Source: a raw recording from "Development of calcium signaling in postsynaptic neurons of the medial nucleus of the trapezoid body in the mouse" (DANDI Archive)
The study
The MNTB is an auditory brainstem relay of glycinergic neurons, each driven by a giant glutamatergic synapse, the calyx of Held. The authors image calcium in brainstem slices from mice aged one day to three weeks, spanning hearing onset at about day 12, while giving receptor agonists or trains of electrical stimuli.

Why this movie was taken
It is one of many recordings made to compare ages and receptors; nobody chose it for what it shows, and it may be uneventful. The mouse is postnatal day 3 (a copy is filed as day 1). GABA and glycine are applied (the session name says only GABA); times and doses are not stored. Widefield GCaMP fluorescence brightens as calcium rises. Left: fluorescence, uncorrected for bleaching. Right: dF/F against the first 40 s, smoothed and roughly bleach-corrected, background not subtracted; black is -1.7%, dark grey no change, white +5.0%. The clip covers 0 to 594.9 s in 100 frames, about 6 s apart (every second raw frame, pixels binned 4x4). Scale not recorded; orientation may be rotated or mirrored. Motion is uncorrected: paired light and dark edges suggest movement, slow darkening may be bleaching, and horizontal bands or uniform shifts may be optical.

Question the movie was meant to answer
Does calcium in MNTB cells at this age change when GABA and glycine are applied, and if so, in which cells, when and in what direction?

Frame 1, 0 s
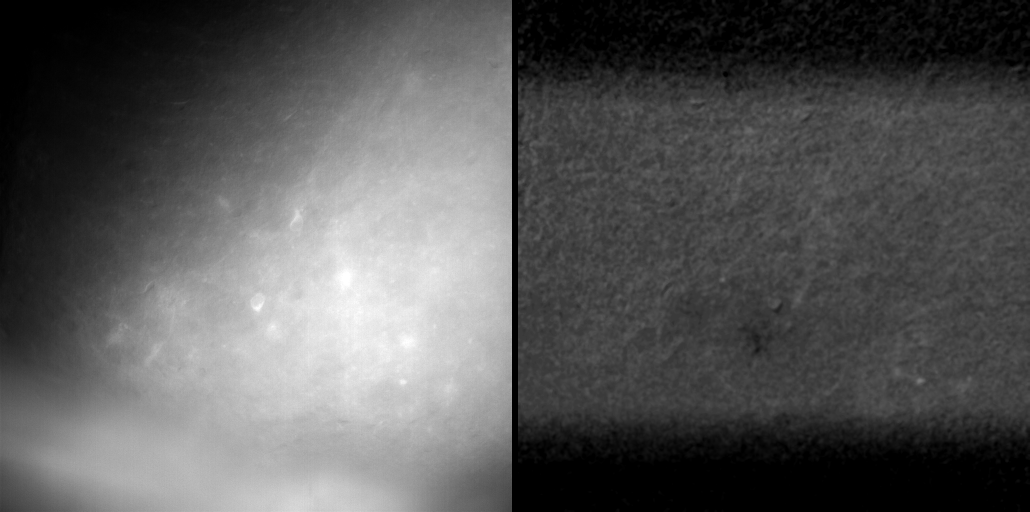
The medial nucleus of the trapezoid body is a cluster of glycinergic neurons that relay timing signals from the opposite cochlear nucleus. In mice at postnatal day 3, only some larger terminals have formed near these cell bodies, with large calyces of Held clear by day 7 (PMC5395213), and the ears are still deaf. Most immature neurons also keep chloride high, typically through NKCC1 import and weak KCC2 export, though exceptions are reported (PMC4060731). When GABA-A and glycine receptors open, chloride can therefore leave the cell and depolarize it, perhaps enough to open voltage-gated calcium channels. If chloride is already low, or if the open receptors simply shunt the membrane, calcium should stay flat or fall. The agonists test which of these holds, and GCaMP reports the result.

At the start the tissue looks quiet. A few cell bodies, some with short processes, stand out from a diffuse glow of out-of-focus cells and neuropil, and their resting brightness may reflect GCaMP expression as much as calcium. One small branched patch, with a fainter halo, sits below its own 40 s average, so its calcium may rise later in the baseline. Its shape would fit a glial cell or a neuron with dendrites. A few small spots away from it sit slightly above theirs, by about 0.3%, perhaps fading activity. The light-dark edge on the bright soma nearby suggests slight movement, and the dark bands spanning the slice are probably optical.

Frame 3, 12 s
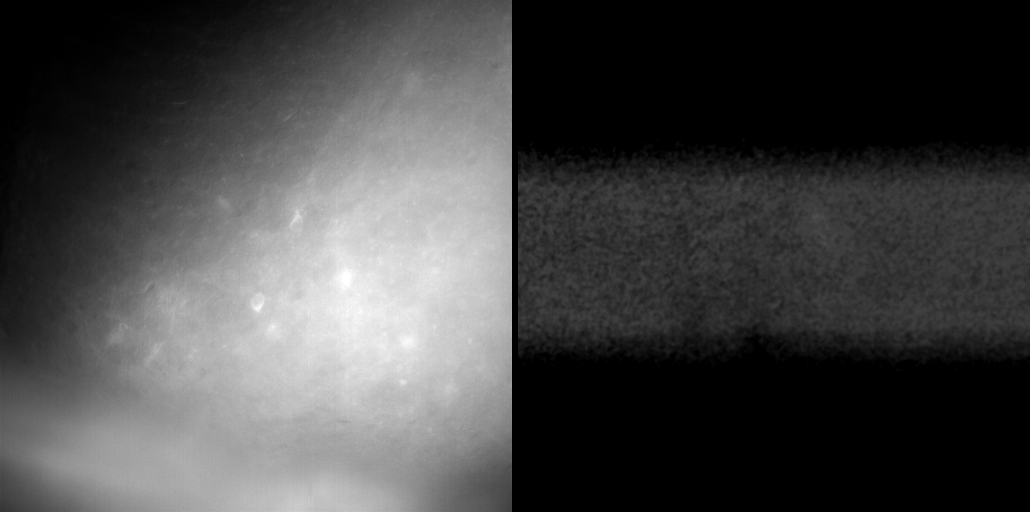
The nucleus stays at rest over these 12 s: no MNTB cell body shows a calcium rise that stands out from the noise, and the labelled somata keep the same relative brightness. This is still inside the 40 s baseline, so the quiet says nothing yet about how the cells handle chloride. It does suggest that few of them are firing in bursts large or long enough for GCaMP to catch at this sampling, though brief single spikes could be missed.

The small branched cell remains below its own average at 6 s, and its upper part still looks low at 12 s, so its low start is probably real rather than noise. A later calcium rise in that cell would explain it, but so would slow movement or focus drift. The bands across the tissue turn from dark to bright and back within two frames, regardless of cell boundaries, which supports an optical cause and hides calcium changes beneath them.

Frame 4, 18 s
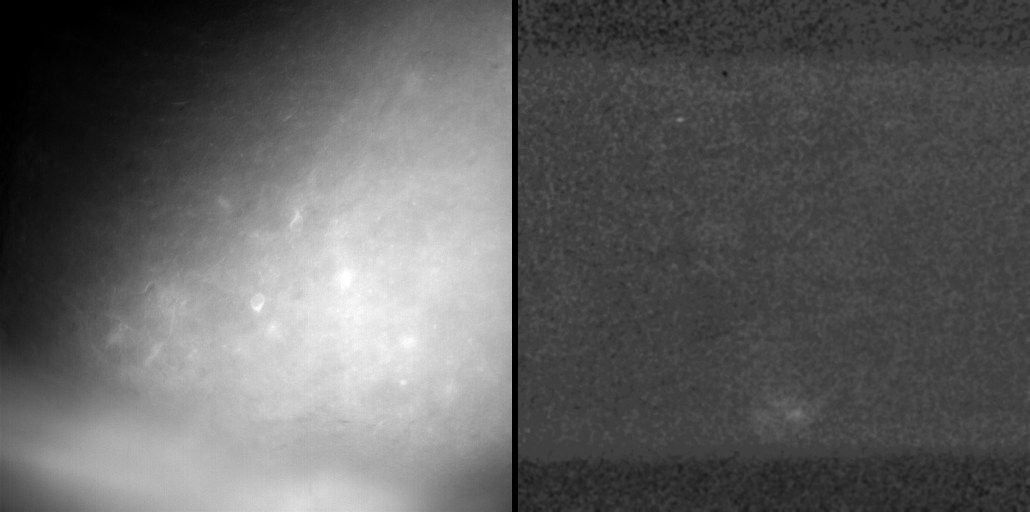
One cell near the edge of the nucleus probably has raised calcium at 18 s: a compact core, brighter than its own average by only about 1%, sits in a softer halo. The core could be a soma and the halo its processes or scattered light from below the focal plane, since no distinct cell body stands out there in the fluorescence. The dark band covered this spot at 12 s, so the onset cannot be timed. It could be a spontaneous transient, which other work reports in immature neurons and astrocytes, and its blurred, patchy outline fits either. With the neighbours flat, this does not look like a nucleus-wide agonist response, and a single frame cannot rule out movement.

The branched cell that began low gains about half a percent between 12 and 18 s and now matches its surroundings. So abrupt a step fits a small calcium rise better than the slice's slow, even creep, though a brief focus shift is not excluded. The other somata stay quiet.

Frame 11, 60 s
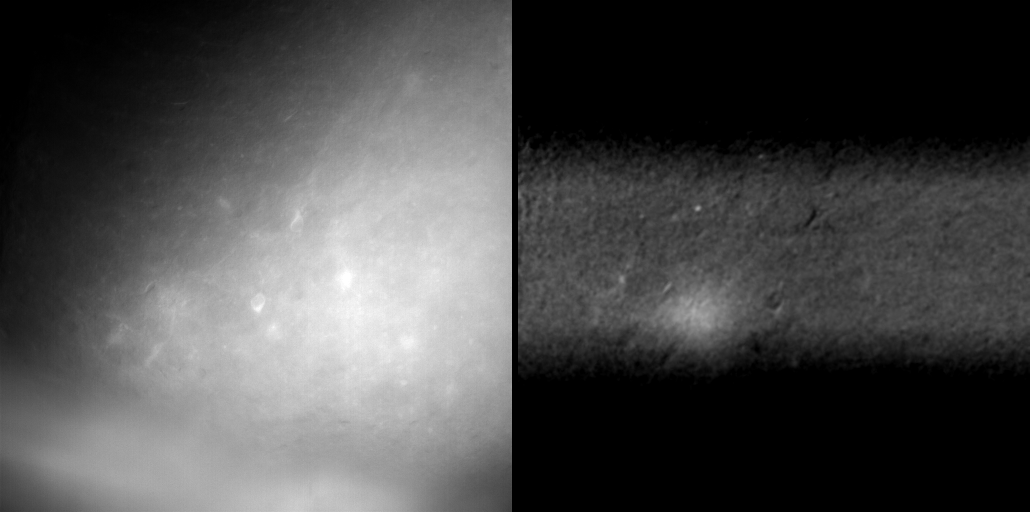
One cell, or a small local group, raises its calcium well above baseline by 48 s and holds it through 60 s. The rise of about 2% fills a soft-edged patch several cell bodies wide, beside the bright soma in the cluster of labelled cells. Only a faint hint was there at 36 and 42 s, so most of the rise falls within the 6 s before 48 s. A plateau of at least 12 s outlasts a single spike. The breadth and faint radiating streaks fit an astrocyte with bushy processes, but a deeper neuron, blurred by scatter, could look similar.

Most visible somata show no comparable rise, so this is not yet a nucleus-wide depolarizing response. It could be spontaneous or an early agonist effect. The paired edges on the bright soma and a process-bearing cell come from a slow, steady creep of the slice under way since the start, which poorly explains so sudden and smooth a patch. The 18 s signal was gone by 24 s, fitting a brief transient. At 60 s broad dark bands, probably optical, hide much of the tissue.

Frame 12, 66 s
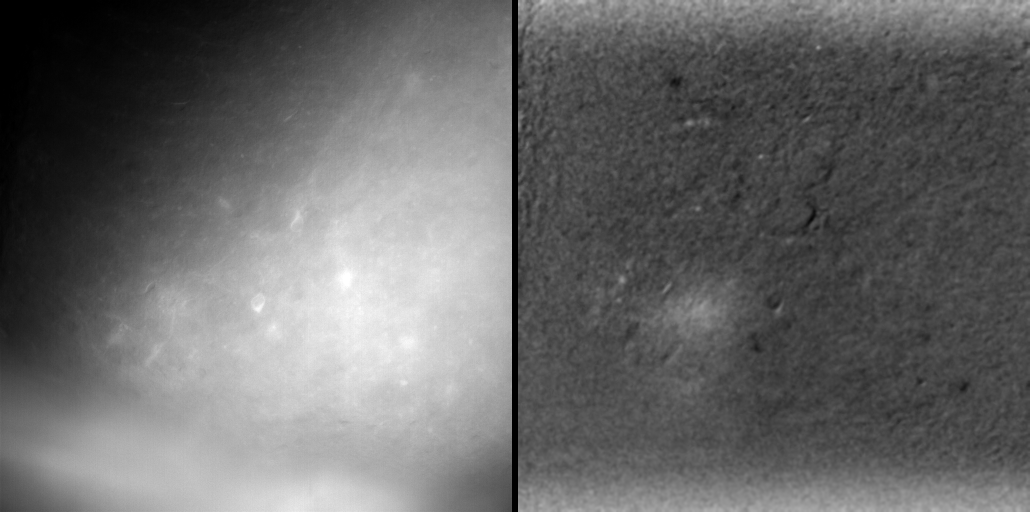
The active cell or local group is now letting its calcium fall. Its patch stands roughly a third less above the surrounding tissue than at 60 s, but has not returned to baseline, and it has so far faded in place rather than travelling as a wave. A rise mostly within about 6 s, a plateau and then a decay over seconds probably reflect release from internal stores or sustained entry, followed by pumping back into stores and out of the cell. That slow course fits an astrocyte, though a burst-firing or depolarized neuron below focus remains possible.

With the dark bands gone, a second, much weaker patch shows just below the first; it could be a neighbour or more of the same cell's processes, and its onset was hidden. The branched cell has slipped back below its own average, so its small rise during the baseline is over. Most other somata remain flat, and the edges on the bright soma still indicate a small shift. At this moment there is no nucleus-wide rise or fall, so either the agonists have not arrived or most cells do not respond detectably.

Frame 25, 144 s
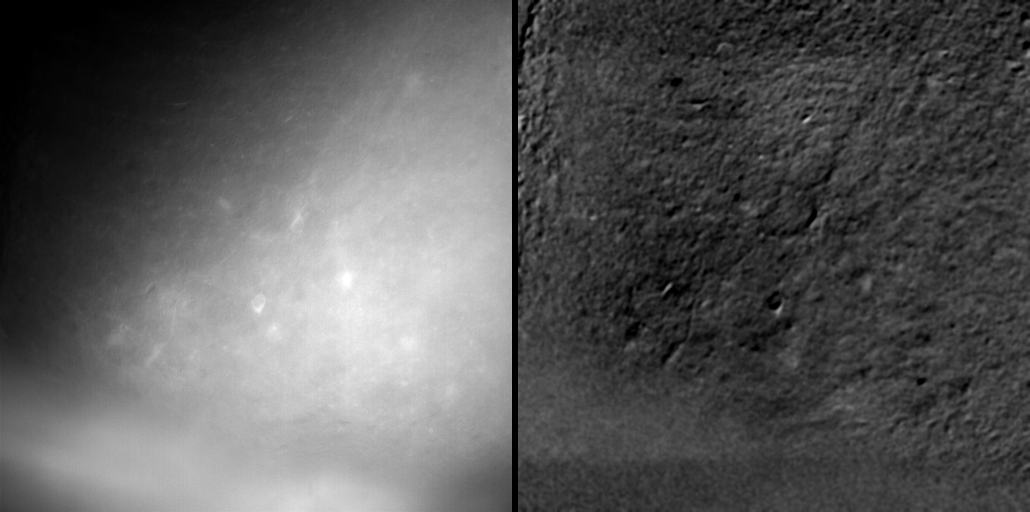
A second local calcium rise flares at 72 s next to the first, while the first is still decaying. It reaches about 2% within 6 s, is centred beside the thin process some two to three soma lengths away, and its glow covers roughly 1.4 times the area of the first. By 78 s it is nearly gone. A neighbour firing independently, or activity passing between coupled cells, could explain the order; scatter hides which. So short a flare fits a neuronal burst as well as an astrocyte.

The first patch clears to near baseline by about 90 s, and the weaker patch just below fades more slowly, past 102 s. Slow pumping into stores and out of cells would fit, and the recovery argues for true transients.

Between about 114 and 144 s the tissue where the first transient occurred drifts below baseline by less than 1%. Shunting or hyperpolarizing inhibition could do this, but the slice is still creeping, so movement, focus or bleaching is at least as likely. A weak, streaky bright patch at the lower margin grows from about 108 s, and a fainter one appears below the ring-shaped soma from 126 s. No nucleus-wide rise has appeared.

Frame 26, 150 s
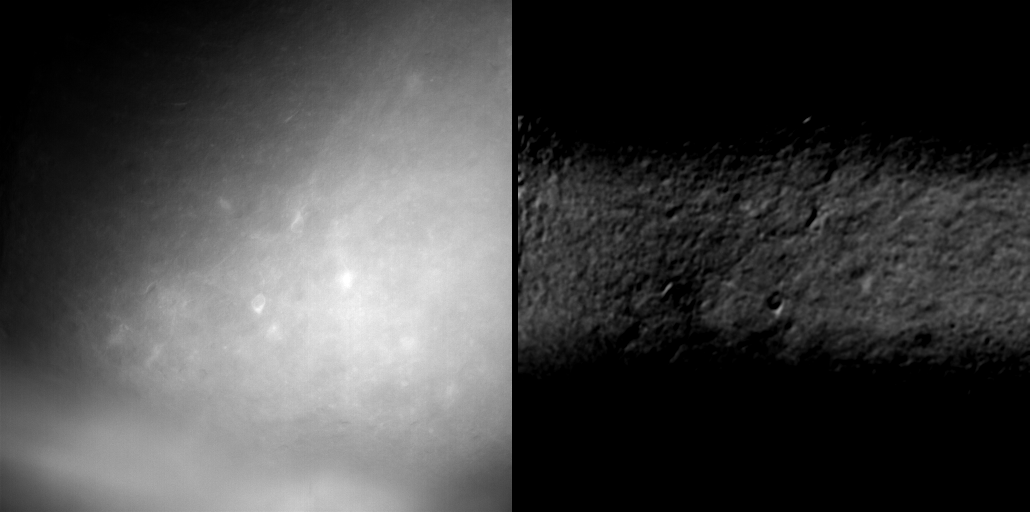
Calcium appears to drop abruptly where the 48-66 s transient occurred. Between 144 and 150 s this site beside the thin process falls by a further half percent or so within one 6 s step, after drifting slowly below baseline. The slice moves almost nothing in that step, and bleaching is too gradual, so a fall in calcium or a small focus jump is more likely. A cell that had some resting activity could lose it if GABA or glycine receptors now shunt or hyperpolarize it, but nothing here times the agonists.

The other somata in the visible strip keep the same relative brightness. The loss of signal above and below is almost certainly the optical banding again: it follows straight, slice-wide edges and cuts across cells, while the same cells remain visible in the fluorescence. It should not be read as GABA or glycine lowering calcium. The band's edge lies close to the low site, so its depth is uncertain. The weak patch at the lower margin is hidden.

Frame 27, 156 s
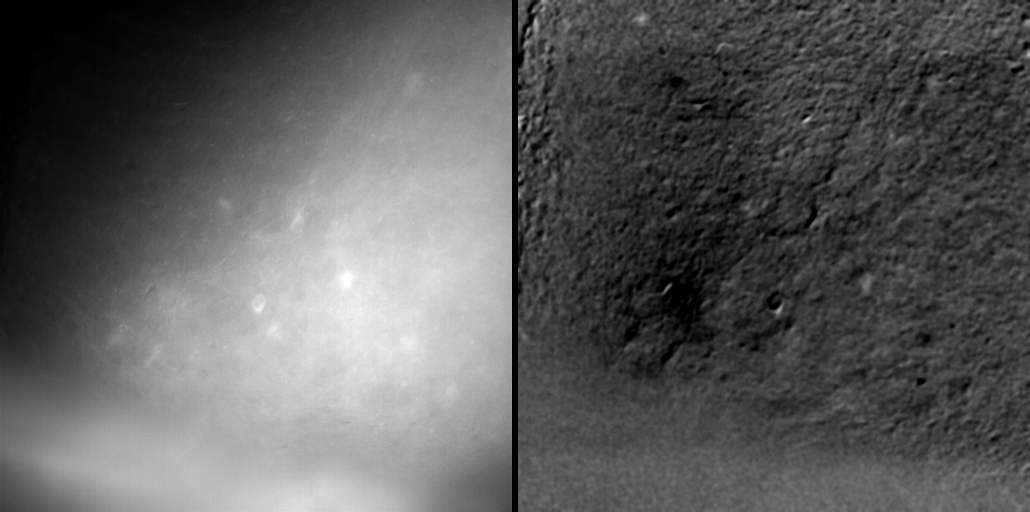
The site that was active at 48-66 s now sits below its early baseline, by roughly 1% at its core, while most of the nucleus stays near baseline. With the band gone, this soft-edged low patch beside the thin process remains, so the band's edge did not create it. It coincides with the peak of the earlier transient, so the same cell or group probably supplies both signals.

A real calcium drop is possible if GABA or glycine receptors now shunt or hyperpolarize these cells. The fall came in one step, which argues against bleaching; sideways movement explains the paired edges on the ring-shaped soma and process better than this broad dip. The slice's steady creep halts at about this time, however, so a change in focus or perfusion may have come with it. A fainter low area farther up, away from the cluster, also favours caution. The streaky patch at the lower margin is still faintly raised, as is the small patch below the ring-shaped soma. No nucleus-wide depolarizing response is visible.

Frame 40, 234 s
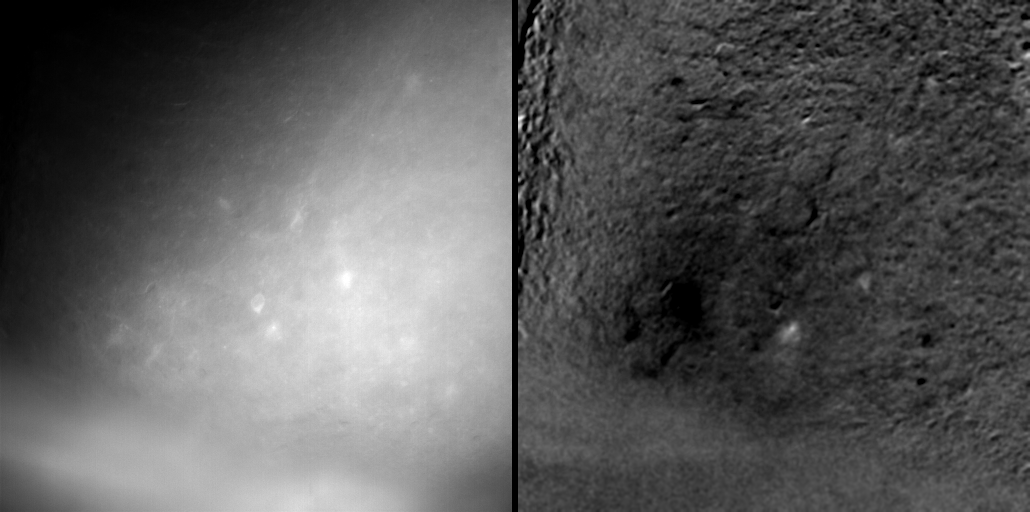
One labelled cell just below the ring-shaped soma slowly raises its calcium, or appears to. It is about half a percent above its surroundings at 156-168 s, distinct by 180 s, and climbs to about 2% above them by 234 s, within a faint halo. A climb over more than a minute is much slower than the 48-66 s transient. It could reflect sustained depolarization with calcium entry, including by chloride efflux, or slow store release. Its brightening survives when the slice's movement is followed, so sideways shift does not explain it, but its soma also looks crisper while the ring-shaped soma's bright lower edge fades, so focus drift could contribute.

The low group beside the thin process stays down throughout, with its core deepest at about 174-200 s and slightly shallower by 234 s. That persistence rules out a passing band, but calcium loss and drift remain possible: the slice's creep reverses in the same period. The brightest soma holds a small, steady elevation, already present at 156 s. Most other somata stay flat, so any agonist effect so far is confined to a few cells, without a common direction.

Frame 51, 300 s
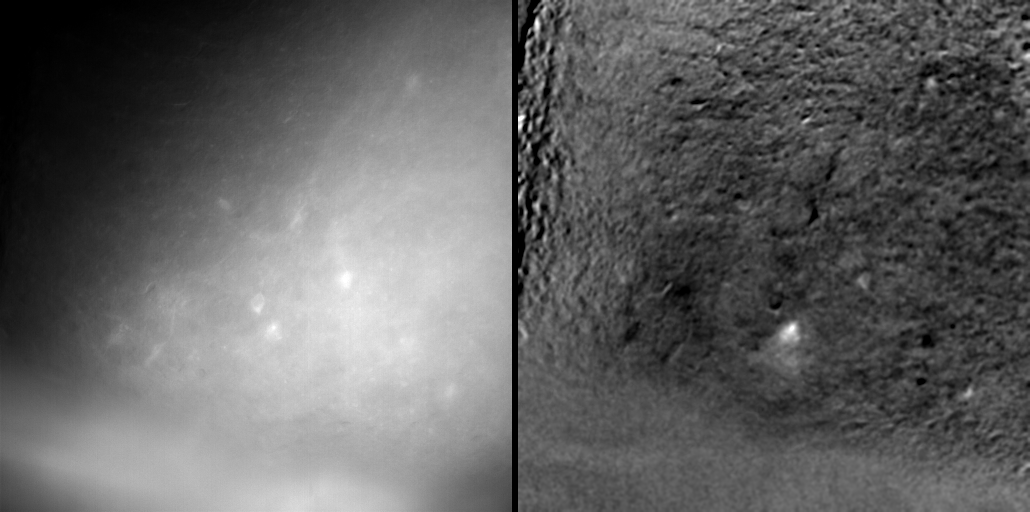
The cell below the ring-shaped soma keeps raising its calcium, reaching perhaps 3-4% at its core. Between 288 and 300 s a fan-shaped area spreads the rise below it. That step is quicker than the preceding climb and could be calcium entering its processes, as in an astrocyte or dendrites, or a deeper neighbour joining in.

The low group beside the thin process recovers much of the way to baseline between 276 and 300 s, while the edges on that process barely change. Bleaching would not reverse like this. Calcium may be returning as inhibition lifts, or a fresh rise may be offsetting the dip; a subtle refocus remains possible.

Above that group, one cell fires a brief transient: absent at 258 s, bright with a halo at 264 s, weak at 276 s and nearly gone by 288 s. These changes are staggered and local, so they look more like individual cell activity than a shared GABA or glycine response.

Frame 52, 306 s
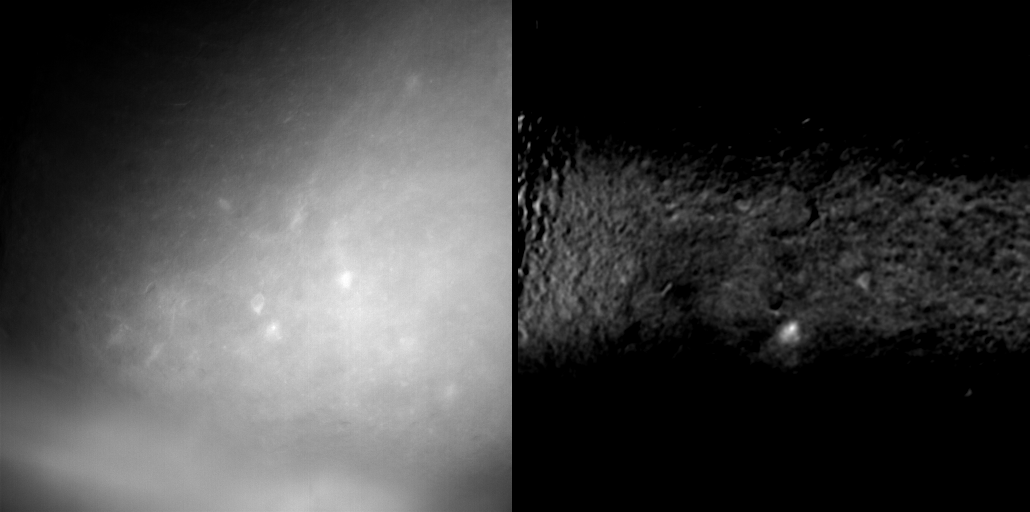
The cell below the ring-shaped soma holds its calcium high over these 6 s. Its core still stands far above its immediate surroundings, although the optical band has returned and its edge crosses here. Part of the fan below it also stays brighter than tissue at the same level, so the spread seen at 300 s has probably not collapsed; its apparent dimming follows the band and cannot be read as calcium clearance. An elevation now lasting over two minutes needs continuing entry or store release to balance the pumps. That could be sustained depolarization or glial signalling, with some focus drift still possible.

Beside the thin process, a small dark core remains below its neighbours, so the recovery I described at 300 s is incomplete. Elsewhere in the visible strip the somata stay flat. The loss of signal above and below spans the slice regardless of cells, so it is not evidence of GABA- or glycine-driven inhibition.

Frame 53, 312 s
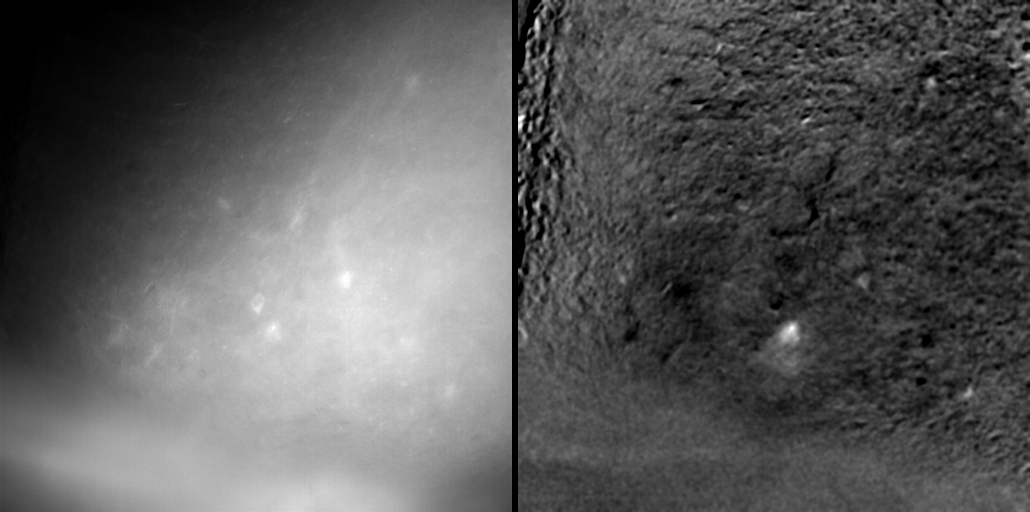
The cell below the ring-shaped soma keeps its calcium high. With the band gone, the fan below it is still clearly raised, though less than the core, so the spread first seen at 288-300 s has lasted at least 12 s. A strong core with a weaker, persistent skirt fits a soma with processes, or scattered light from a deeper neighbour that is also active. Neither settles whether it is a neuron or an astrocyte.

Several other labelled somata sit below their early baseline as compact dark spots: beside the thin process, at two places nearby, and probably across the nucleus. The clearest of these compact somata was already low before 150 s and has deepened gradually rather than in a step. That slow, one-way course fits bleaching of well-labelled cells or focus drift better than a GABA or glycine response with a definite onset, though slightly lower resting calcium is not excluded. The group beside the thin process is different, because it dropped abruptly and has partly recovered. The brightest soma stays slightly raised, so the cells still share no direction.

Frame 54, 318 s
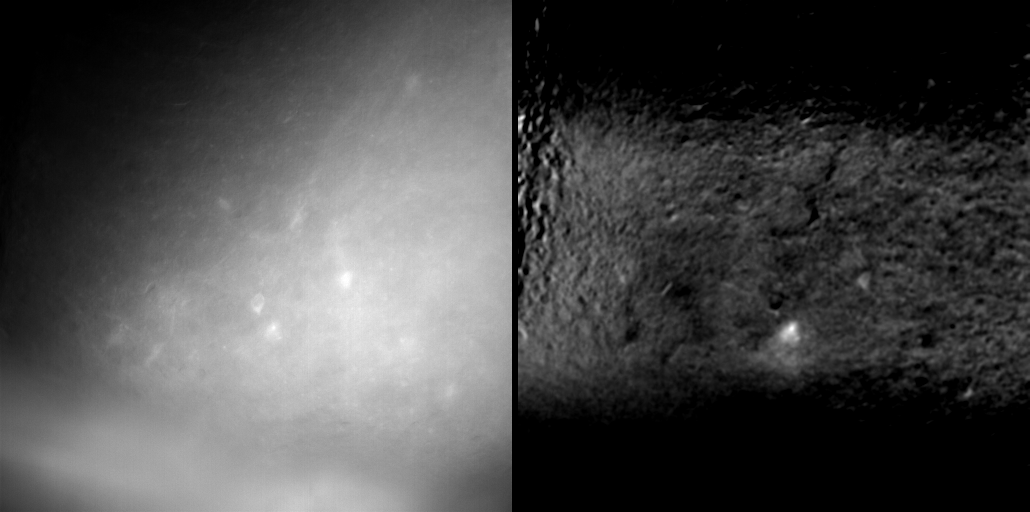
The MNTB cells show no new calcium change over these 6 s. The cell below the ring-shaped soma stays strongly raised, and its fan remains brighter than tissue beside it, fading only toward the edge of the returning optical band. Its calcium supply, whether entry or store release, is therefore probably still keeping pace with the pumps, unless focus drift accounts for part of the signal.

The low spots beside the thin process and at a neighbouring labelled soma persist in the same places, so they are not single-frame noise. Their steadiness is compatible with a lasting fall in resting calcium under GABA or glycine, but equally with bleaching or a settled focus shift. The dark spot on the ring-shaped soma still has a light lower rim, which makes displacement the likelier cause there. The brightest soma remains slightly raised. The slice-wide darkening above and below hides those cells and is not evidence of inhibition.

